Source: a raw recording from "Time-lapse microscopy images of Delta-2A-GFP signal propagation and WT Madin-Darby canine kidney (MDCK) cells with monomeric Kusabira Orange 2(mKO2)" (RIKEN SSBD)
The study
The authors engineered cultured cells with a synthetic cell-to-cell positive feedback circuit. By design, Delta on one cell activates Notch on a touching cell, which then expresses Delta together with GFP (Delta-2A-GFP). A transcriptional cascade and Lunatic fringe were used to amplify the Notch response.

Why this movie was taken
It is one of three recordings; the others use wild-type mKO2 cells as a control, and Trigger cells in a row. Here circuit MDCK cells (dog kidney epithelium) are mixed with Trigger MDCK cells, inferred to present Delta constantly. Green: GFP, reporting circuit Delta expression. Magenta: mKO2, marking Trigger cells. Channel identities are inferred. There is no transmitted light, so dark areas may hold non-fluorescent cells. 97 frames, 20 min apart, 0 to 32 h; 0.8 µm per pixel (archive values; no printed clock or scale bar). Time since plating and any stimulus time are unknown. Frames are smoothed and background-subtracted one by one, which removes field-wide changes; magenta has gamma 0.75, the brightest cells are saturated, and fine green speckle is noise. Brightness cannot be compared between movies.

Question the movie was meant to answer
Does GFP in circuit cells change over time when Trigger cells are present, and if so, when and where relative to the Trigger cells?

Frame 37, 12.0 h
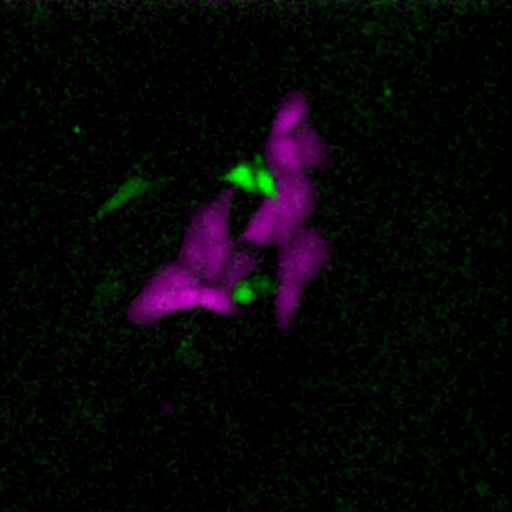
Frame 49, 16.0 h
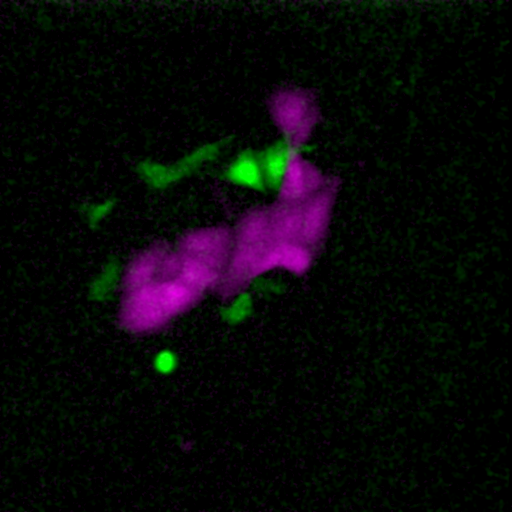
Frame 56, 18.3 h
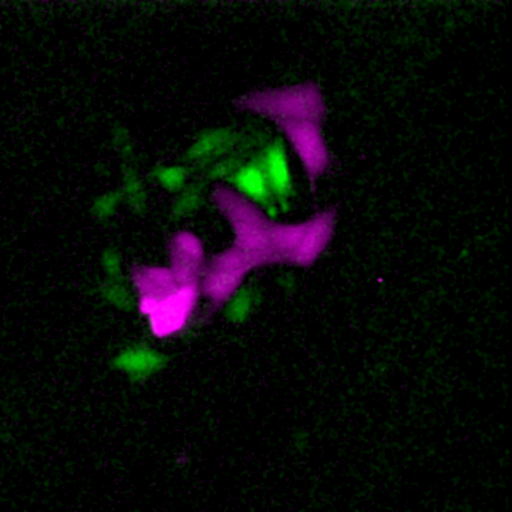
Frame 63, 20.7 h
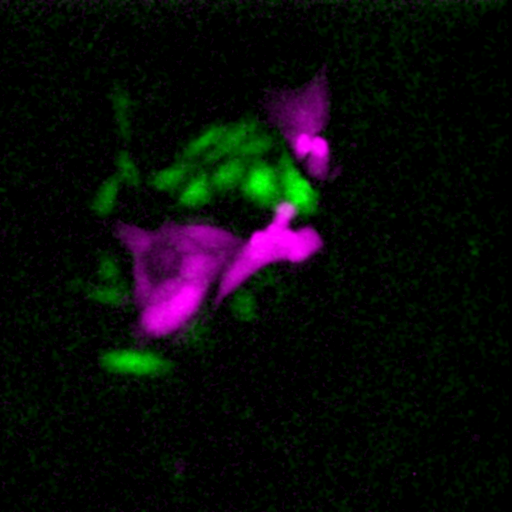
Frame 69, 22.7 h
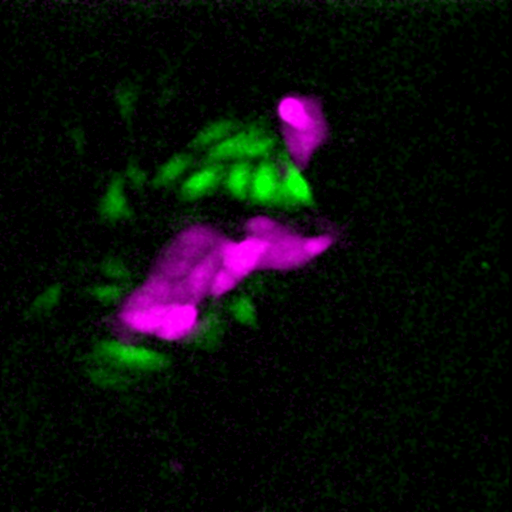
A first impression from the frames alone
A detached mKO2-positive speck is carried for about 23 h, and a weak GFP-positive cell later appears at it. Seen: a small faint mKO2 speck, far too small for a cell, is present by about 9 h several cell lengths from any Trigger cell. It can be followed in nearly every sampled frame on a slow, smooth path, as if riding on or in an unseen cell. From about 25 to 27 h a faint slender GFP-positive body lies at the speck. Around 28 to 31 h the spot itself shows in both channels and then mainly as GFP. No GFP chain links this cell to the cluster. Inference: a piece of Trigger cell (membrane fragment, debris or engulfed body) may have carried Delta to a distant circuit cell and switched it on without whole-cell contact. This would be an unplanned route for a contact-only circuit. Autofluorescent debris or a lysosome beside a leaky cell is a strong alternative.

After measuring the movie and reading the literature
Red speck drifts with a faint green halo
One tiny red particle drifts for about 23 hours far from the red signalling cells and gains a faint green halo of unknown nature, while the brighter green cell that later meets it first lit up some 30 micrometres away, so nothing here shows that the particle switched a cell on.

The claim needs a Delta label, a third channel and control specks. None exists, and there is one speck in one movie, so its cause is untested. The circuit lights a cell when a touching neighbour shows Delta; the first reader asked whether a drifting red speck had delivered Delta at a distance.

Seen: the speck is real. It stands several-fold above background from 9.3 h, follows one coherent path, and lies about 55-105 um from the nearest Trigger cell. Its origin is not seen.

Seen: the brighter slender GFP body did not first appear at it. As it brightens, at about 23-26 h, its centre is 28-33 um from the speck. It stays nearly still while the speck moves to it, and they meet at 26.3-27.7 h. Another GFP object lay 24 um away when its track began, so outward spread is possible. So is spontaneous switching: 8 of 11 tracks in the wild-type control start over 24 um from mKO2, as do 18 others of 37 here, though tracks may be fragmented and some are debris-sized. Spontaneous activation is described in a synNotch juxtacrine circuit.

Against my reading, a very weak halo travels with the speck and precedes that body. Green objects lie beside the speck in 7 of 15 frames from 53 to 67 and 13 of 16 from 68 to 83, against 2 of 120 and 5 of 128 control frames. It is not bleed-through: Trigger cells with much more red show almost no green. Frames 59-63 include a passing green fragment, and similar mean levels occur at about 6-12% of comparable positions. The halo could be a weakly activated carrier, a leaky carrier or autofluorescence; these pixels cannot choose. The gap between halo and body is dark in narrow profiles but slightly raised in wider boxes, so one long cell is not excluded, although the two ends hardly move together.

The bright dual-colour spot at 28-31 h is a separate event. Compact green rises to saturation, then collapses in one 20-min frame while red and the body persist. That suits a fragment or bleb, not GFP turnover. Similar losses: 3 of 20 compact-blob frames here including this one, 1 of 39 in the control.

Ligand on vesicles or beads can activate Notch, so the idea is possible but not new in kind. The source paper could not be read. Verdict: a real speck with a real faint halo; the brighter cell probably lit independently; whether the speck activated anything cannot be told.

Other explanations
1) Trigger fragment with Delta weakly activates its carrier (about 10%). For: halo absent from the ring average in frames 29-52, then rising, and co-travelling with the speck. Against: n=1; 4 of 24 early frames already show green near it; a matching mean level is passed by about 6-12% of positions 60-110 um from Trigger cells; origin from a Trigger cell never seen; later brighter body lit elsewhere.
2) Debris, lysosome or dying cell with autofluorescence, no Trigger origin (about 15%, separate from the main reading). For: small, long-lived, changing weak green. Against: no third channel; early red is clear while green is at control level, so it is not equally bright in both.
3) One elongated cell, body at one end and speck with halo at the other (about 10%; would make the body and halo one cell, compatible with 1). For: 30 um is a plausible length; wide-box gap averages about 5; later merging. Against: narrow gap 2-4; little co-movement (step correlation 0.06 in y, 0.36 in x).
4) Noise, bleed-through or export artefact (<2%). Against: coherent motion; pixels inside Trigger cells with far more red have green of only 2.4-3.7; halo-red correlation is 0.56 raw but 0.17 detrended.

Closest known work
Nearest opened: PMC13232235 (passages read): a synNotch juxtacrine-activator circuit shows spontaneous local activation that spreads. Same: ON cells without a sender. Differs: synNotch, fibroblasts, no red particle. What is left as new is only one untested particle with a faint halo.
PMC12343779 (passages read): JAG1-bearing exosomes activate Notch in recipients, blocked by JAG1 antibody. Same: ligand on particles. Differs: exosomes, native liver pathway, no visible speck.
PMC5617834 (passages read): ARMM vesicles deliver NOTCH receptor beyond touching cells; it cites exosomal Delta-like 4. Differs: receptor transfer.
PMC8391929 (abstract in search only): bead-immobilised Jagged1 activates Notch.
PMC10796381 (abstract only): soluble multivalent Jag1 activates Notch without pulling force.
PMC7956485 (abstract only): trogocytosis between non-immune cells.
PMC7411240 (opened): Notch patterning review; no match for exosome or Matsuda.

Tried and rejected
Changed after re-checking: my first draft called the finding not supported because GFP onset preceded contact. That holds for the brighter body only; the faint halo came first, so the verdict is now 'cannot tell'.
Backward tracking to a Trigger origin: unreliable before about frame 28. Other specks: the remaining long red tracks listed lie at the top image edge (y 0-8); WT gave 4 single-frame detections. WT has different contrast and a quieter red background, so absence is weak evidence.
Processing: smoothing could widen the speck but a ring beyond 4 px and per-frame counts without averaging agree; background subtraction is a smooth surface and would not make a halo that moves with the speck (inference). Averages aligned on red only, with controls moved on the same path. Bleed-through and colour compression: rejected. Weak levels are near detection, so onset times are upper limits.
Brightening as proof of autofluorescence: rejected, Trigger cells brighten too (median 45 -> 163).
Not runnable: third-channel test, Delta on the speck, cell outlines, onset at specks in the control. Not calculated: chance rate of the speck meeting a GFP cell.

